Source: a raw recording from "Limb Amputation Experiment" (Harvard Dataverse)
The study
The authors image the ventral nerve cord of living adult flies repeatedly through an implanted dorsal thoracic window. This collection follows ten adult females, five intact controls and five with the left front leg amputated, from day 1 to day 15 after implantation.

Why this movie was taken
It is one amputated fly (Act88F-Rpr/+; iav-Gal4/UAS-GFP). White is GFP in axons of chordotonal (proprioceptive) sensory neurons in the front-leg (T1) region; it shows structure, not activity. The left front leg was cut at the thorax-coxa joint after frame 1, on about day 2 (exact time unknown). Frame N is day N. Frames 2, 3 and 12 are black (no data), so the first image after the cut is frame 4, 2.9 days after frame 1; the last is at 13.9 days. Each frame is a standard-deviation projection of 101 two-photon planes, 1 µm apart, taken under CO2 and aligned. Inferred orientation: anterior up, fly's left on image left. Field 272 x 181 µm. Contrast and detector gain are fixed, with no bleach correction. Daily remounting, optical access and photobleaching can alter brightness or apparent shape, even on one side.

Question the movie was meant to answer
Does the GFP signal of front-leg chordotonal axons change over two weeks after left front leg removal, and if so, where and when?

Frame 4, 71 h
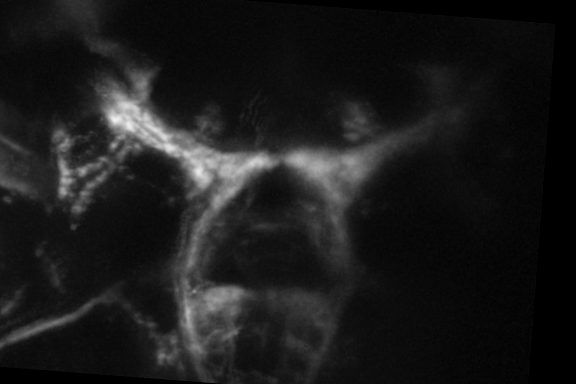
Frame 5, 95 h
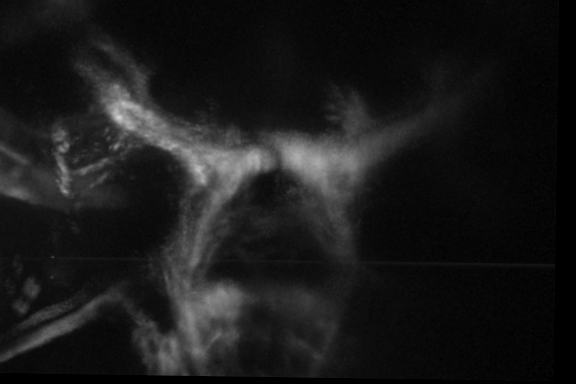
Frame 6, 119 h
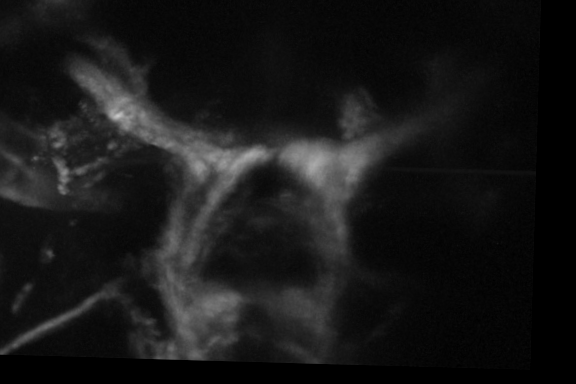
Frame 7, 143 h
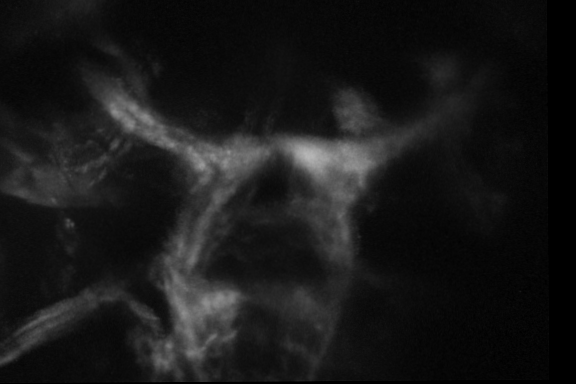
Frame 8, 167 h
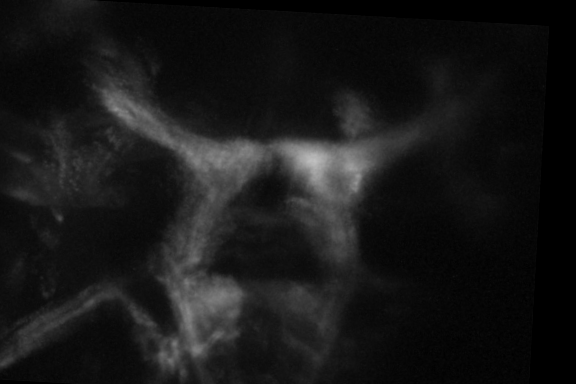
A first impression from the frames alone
GFP persists in the severed leg-nerve bundle for about twelve days after the cut. Seen: the left bundle dims but runs without a gap into T1 in every usable frame to 334 h. Established: cut front-leg taste axons are reported as no longer visible after two days (PMC5565368, cited in the notes). Inference: the bundle may contain uncut labelled axons, the proprioceptor axons may degenerate unusually slowly, or stable GFP may be held in dead remnants or glia. Survival of truly severed proprioceptor axons would be new, but GFP alone cannot show it.

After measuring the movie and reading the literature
Faint nerve glow outlasts a fly's cut leg
In four of four flies examined after a front leg was cut off, the glowing nerve bundle that had served it faded strongly but left a faint trace two weeks later, and these images cannot tell whether the trace is uncut fibres, slowly cleared remains or background glow.

The cause of this lingering glow could not be tested. Telling uncut axons from dead remnants needs a marker of axon origin, electron microscopy or an unlabelled control fly, and the movies contain none of these. What follows separates what is seen from what is inferred.

When a fly's leg is cut off, its sensory axons lose their cell bodies and should die. In fly 5 the left front-leg bundle could still be traced in 11 of 11 usable frames, to the last day. Its mean brightness fell from 217 to 32 linear units, and its weakest point stayed at least 5.8 times local background. A residual trace was present on the last day in four of four amputated flies opened, but it was clearly continuous to the outer end in only two, fly 5 and LR3.

The same data show a remnant and not preservation. The inner left bundle kept 11-19% of first-day signal in four cut flies, against 66-72% in two controls. The left anterior lobe kept 2-7%, against about half in the controls. Outer-end dimming is less telling: one control's outer bundle also fell to 19%.

The favoured reading (inference, about 82%) is that most leg axons degenerate, leaving uncut labelled axons, slowly cleared debris, or both. Several measurements do not help it. No plateau was proven: the left/right decline slowed after day 7 in four of four cut flies, but only two early slopes were significant, three later slopes were still negative, and a control drifted similarly. Debris should look patchy, and no such trend was found. Uncut axons in a nerve outside the cord need a labelled thoracic sense organ, and I found no paper identifying one. The faintest bundle point on the last day equals a nearby patch that I take to be non-neural, so background glow is a live rival.

The projection cannot invent the bundle, but it flattens about 100 um of depth and can join separate structures, so two-dimensional continuity says nothing about single axons.

The nearest known work is the source paper, PMC9411199, which plots this loss to day 15 and suggests resistant cell types or uncut ascending axons. In the fly wing nerve, debris clears over two to ten days and some axons escape the cut. The contrast with a taste axon gone in two days compares one dissected axon with a dense bundle imaged in vivo. What is left as new is only that the trace extends along the nerve outside the cord. Survival of severed axons is not excluded, but I put it near 5-6%.

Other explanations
1. Severed axons surviving about 12 days as main source: about 6%. For: smooth outline and constant width in fly 5. Against: 81-89% loss of inner signal in 4 of 4; near-total lobe loss in 4 of 4; a published front-leg cut in which the labelled taste axon is gone by 48 h unless Wlds is expressed. Untested: integrity and function.

2. Autofluorescence of sheath or muscle, or scattered light, as main source: about 10%. For: dimmest bundle point equals the nearby patch in frame 15. Against: bundle mean about 3 times the patch; fine longitudinal texture. Untested: no unlabelled fly. In LR4 and LR1, where the outer bundle is near background, this rival is stronger.

3. Incomplete severing as main source: about 2%. For: Results say "near" the joint. Against: trace in 4 of 4; Methods say cut at the joint with scissors.

4. Bleaching or poor access alone explains the dimming: rejected for the inner bundle (0.11-0.19 in 4 cut flies, 0.66-0.72 in 2 controls), not for the outer end, where control C4 fell to 0.19.

5. The taste-axon contrast implies unusual slowness: weak. It compares one membrane-labelled axon per leg in dissected tissue with a dense bundle in vivo.

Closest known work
NEAREST: PMC9411199 (opened; source). Same flies, same loss over 15 days, and the remainder attributed to resistant or uncut axons. Left as new: only that the trace can also be followed out along the nerve, a description without a tested cause.

PMC10227080 (opened, passages): wing nerve; debris cleared gradually across 2, 5 and 10 days, and some axons always uninjured because their cell bodies lie proximal to the cut. Precedent for both favoured components. Differs: wing, other driver, membrane GFP, different animals at each time.

PMC5565368 (opened, passages): front leg cut beside the thorax; Gr22c axon not visible at 48 h, kept by Wlds, debris kept in draper mutants. Differs: one taste axon, dissected tissue, one early time.

PMC5034330 (search abstract only): slower glial clearance in aged fly brain.

PMC10442544 (opened, passages): review of fly nerve injury; passages read do not report lasting chordotonal axons.

PMC3847292 (opened, abstract passage only): locust subcoxal chordotonal afferents; not a test of this case.

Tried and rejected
- Outer stub as a second control for loss: rejected, because it also fell to 0.02-0.03 where nothing was cut (left of C4; right of LR4 and LR1).
- Signal/background minimum as a gap test: kept for fly 5, but it reads as low as 1.7 in intact controls, so low values do not prove a gap.
- Posterior null path: contaminated by T1 and a side branch.
- Width and granularity as signs of fragmentation: no trend; resolution too low to infer intact axons.
- Plateau after day 7: not shown; slopes weak and a control drifts similarly.
- Outer-end dimming as a cut effect: not established, since control C4 shows it.
- Fly 5 frames 13 and 15 left out of the slope fits because deep signal was lost; their ratios of about 1.0 went against the trend.
- Hand-placed regions, one set per fly; not repeated by a second placement.
- Searches for labelled prothoracic sense organs outside the leg and for long-lived severed arthropod axons: nothing direct found.

